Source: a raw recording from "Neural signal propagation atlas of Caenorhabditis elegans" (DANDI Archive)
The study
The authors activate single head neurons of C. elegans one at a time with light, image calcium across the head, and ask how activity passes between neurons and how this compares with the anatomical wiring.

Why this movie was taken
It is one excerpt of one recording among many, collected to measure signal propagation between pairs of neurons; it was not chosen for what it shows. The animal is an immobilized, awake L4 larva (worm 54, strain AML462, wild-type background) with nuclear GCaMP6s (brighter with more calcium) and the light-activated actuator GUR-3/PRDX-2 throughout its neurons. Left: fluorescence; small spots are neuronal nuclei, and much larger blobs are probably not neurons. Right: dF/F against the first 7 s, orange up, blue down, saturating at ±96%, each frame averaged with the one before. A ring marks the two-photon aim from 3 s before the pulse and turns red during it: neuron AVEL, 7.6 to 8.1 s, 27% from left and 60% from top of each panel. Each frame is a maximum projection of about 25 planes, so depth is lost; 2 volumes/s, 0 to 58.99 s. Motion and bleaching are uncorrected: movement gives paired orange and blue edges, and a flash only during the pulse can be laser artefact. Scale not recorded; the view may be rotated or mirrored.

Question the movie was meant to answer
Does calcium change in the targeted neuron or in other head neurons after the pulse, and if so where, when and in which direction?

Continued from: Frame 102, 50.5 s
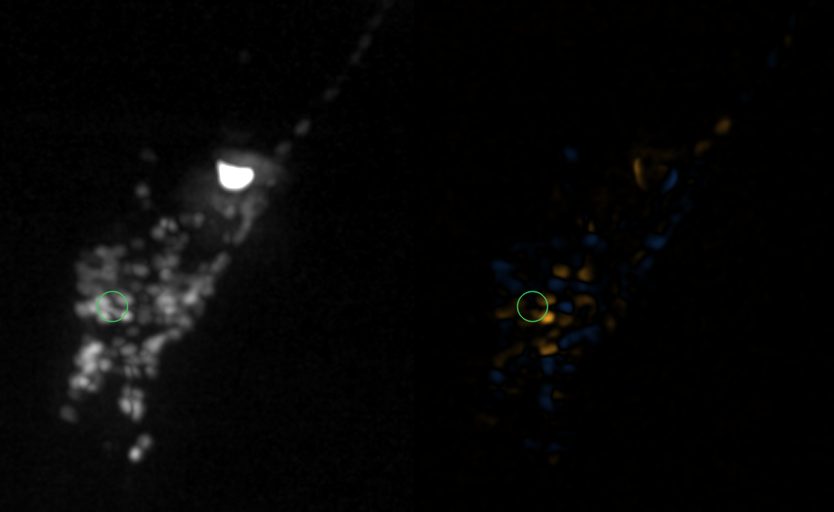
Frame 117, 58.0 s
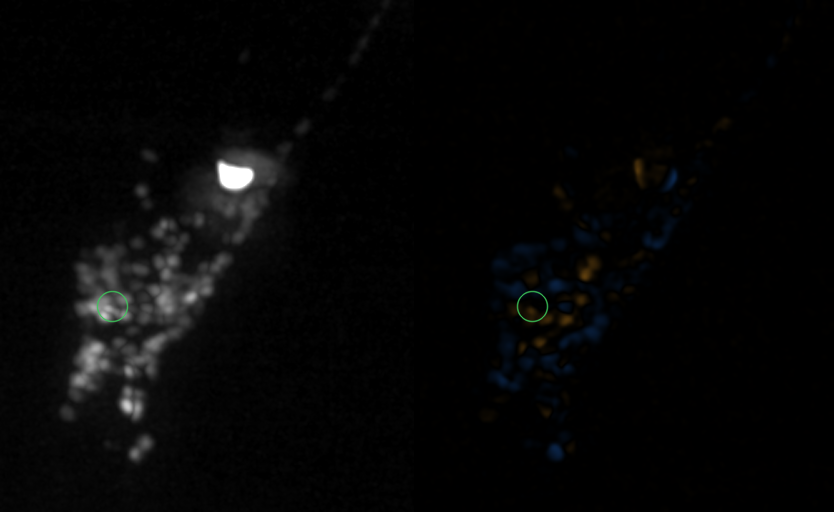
The head network ends this stretch without a clear new calcium event, and the neurons that formed the strong peak at the tail side of AVEL's spot stay at baseline almost 50 s after the pulse. The weak rise that remains is on the spot's ventral edge. It weakens at 52.0 and 54.0 s, returns at 53.0 and 55.5 s, and nearly disappears at 58.0 s. The foremost nucleus dims at 52.0 and 58.0 s, and nuclei tailward of AVEL change outline, so the final loss is probably another head displacement rather than sudden relaxation. The persistent motion edges around the bright non-neuronal body support this.

Several ventral and tailward nuclei stay modestly raised, while weak decreases outline much of the ganglia; bleaching and displacement explain those more simply than broad inhibition. The dorsal, tail-side group, first to respond, is now about 30% below its own baseline, more than the general dimming of the head, so a real fall in its calcium is possible.

The strongest evidence for a response remains the slow build-up over roughly 10 s after the pulse. It fits direct excitation of AVEL followed by recruitment of partners, but one trial cannot exclude a spontaneous network state, nor identify those neurons.

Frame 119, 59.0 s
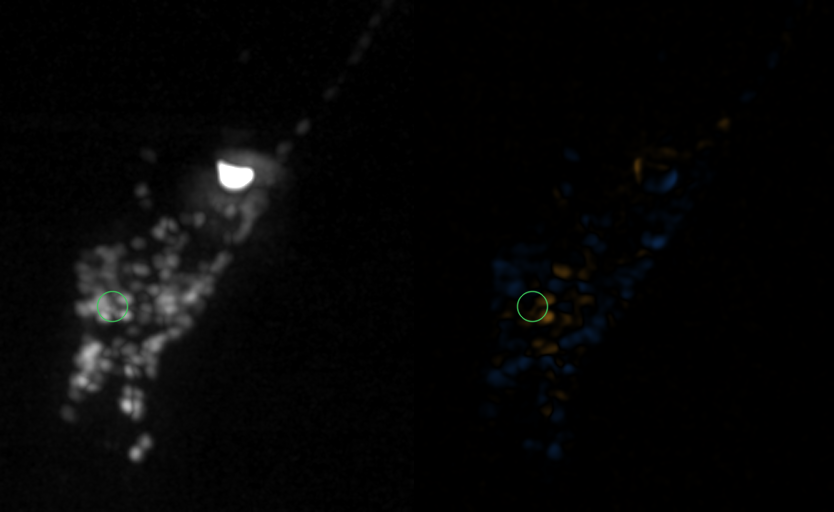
The head has probably moved back toward its other position, and the weak signal on the ventral edge of AVEL's spot returns with it, so its near-loss at 58.0 s was displacement and not calcium relaxation. By 59.0 s two small rises sit on that edge, while the signal inside the spot's nose-side half fades. At the same time the raised patch tailward and ventral of AVEL shrinks as one just dorsal of it appears, a far-anterior nucleus goes from slightly raised to slightly lowered, and the foremost nucleus loses much of its decrease. Separate ganglia trading signal within a second fits movement in position or depth better than synaptic recruitment or inhibition.

The returning signal does not come from the tail-side neurons that were strongest at 14 to 19 s; those remain near baseline, so their response has probably ended. A neuron at the ventral edge may still hold slightly raised calcium about 50 s after the pulse, but the lasting head shift means that this remnant cannot be separated from displacement.

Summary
Neurons of the *C. elegans* head pass graded signals through synapses, gap junctions and neuropeptides, and depolarization raises the calcium that nuclear GCaMP6s reports. Before the pulse (0 to 7.5 s), only weak, reversible fluctuations appeared, probably from small head movements. The pulse gave a brief, broad glow at 8.0 s that was mostly laser light. One nucleus inside AVEL's spot stayed about 50% raised at 8.5 s. Calcium then built up in sequence: a dorsal, tail-side group (half-risen at 10.5 s), two nuclei at the tail side of the spot (12 to 13 s), then a ventral neighbour and an anterior-ganglion nucleus, which started by about 13 s and neared three times baseline at 18.5 s.

The dorsal group fell first, from 16 s. The tail-side nuclei were level until about 19 s, halved by 25 to 29 s and were near baseline from 44 s. The ventral and anterior neurons lasted longer, halving around 28 to 34 s. Many fast rises and falls came from the head shifting between positions. At 59 s only weak rises remained, mainly in a different nucleus on the spot's ventral edge, among weak decreases best explained by displacement and bleaching.

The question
The movie answers this partly. Calcium rose after the pulse inside the aimed spot (8.5 s, then strongly from 10 to 14 s), in a dorsal, tail-side group (10 to 12 s), and in a ventral neighbour and an anterior-ganglion nucleus (from about 13 s, strongest at 18 to 22 s). The anterior nucleus had doubled its brightness before the main head shift, which makes movement an unlikely cause.

AVEL itself probably responded. In other recordings of this dataset, aimed neurons usually show a single flash and then climb over several seconds, as the tail-side nucleus in the spot does here. It lies off the centre of the aim, however, as does the nucleus that stayed bright at 8.5 s, so which is AVEL is uncertain. The clear changes were increases. One small nucleus tailward and ventral of AVEL dimmed gradually to about 45% below baseline, but a change in depth could explain it, so inhibition is unproven. One pulse cannot separate propagation from a spontaneous network state or direct excitation of neighbours.

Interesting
1. Calcium climbed for 6 to 13 s after a half-second pulse. Because aimed neurons in other recordings climb similarly, lingering GUR-3/PRDX-2 signalling may explain much of it near AVEL; recurrent coupling or neuropeptide release could add to it. The slow rise is fairly certain, its cause is not. Repeated and sham pulses, actuator-free animals, and *unc-31* mutants, which lack dense-core-vesicle release, would help.

2. The dorsal, tail-side group was first to rise and first to fall, ending about 30% below its baseline, while the head dimmed by only 4 to 7%. This could be stepwise recruitment with adaptation or later suppression. I am fairly sure of the order, but not of the suppression, which may be displacement. Motion-corrected traces from identified nuclei over many trials would test both.

3. The anterior-ganglion nucleus and the ventral neighbour, far apart, rose and fell on nearly the same slow course, so they may share an input that AVEL or a wider network state drives. Confidence is moderate that their calcium rose and low on the cause. Identifying them, silencing AVEL's transmitter release, and tracking them in three dimensions would separate signalling from spontaneous activity.

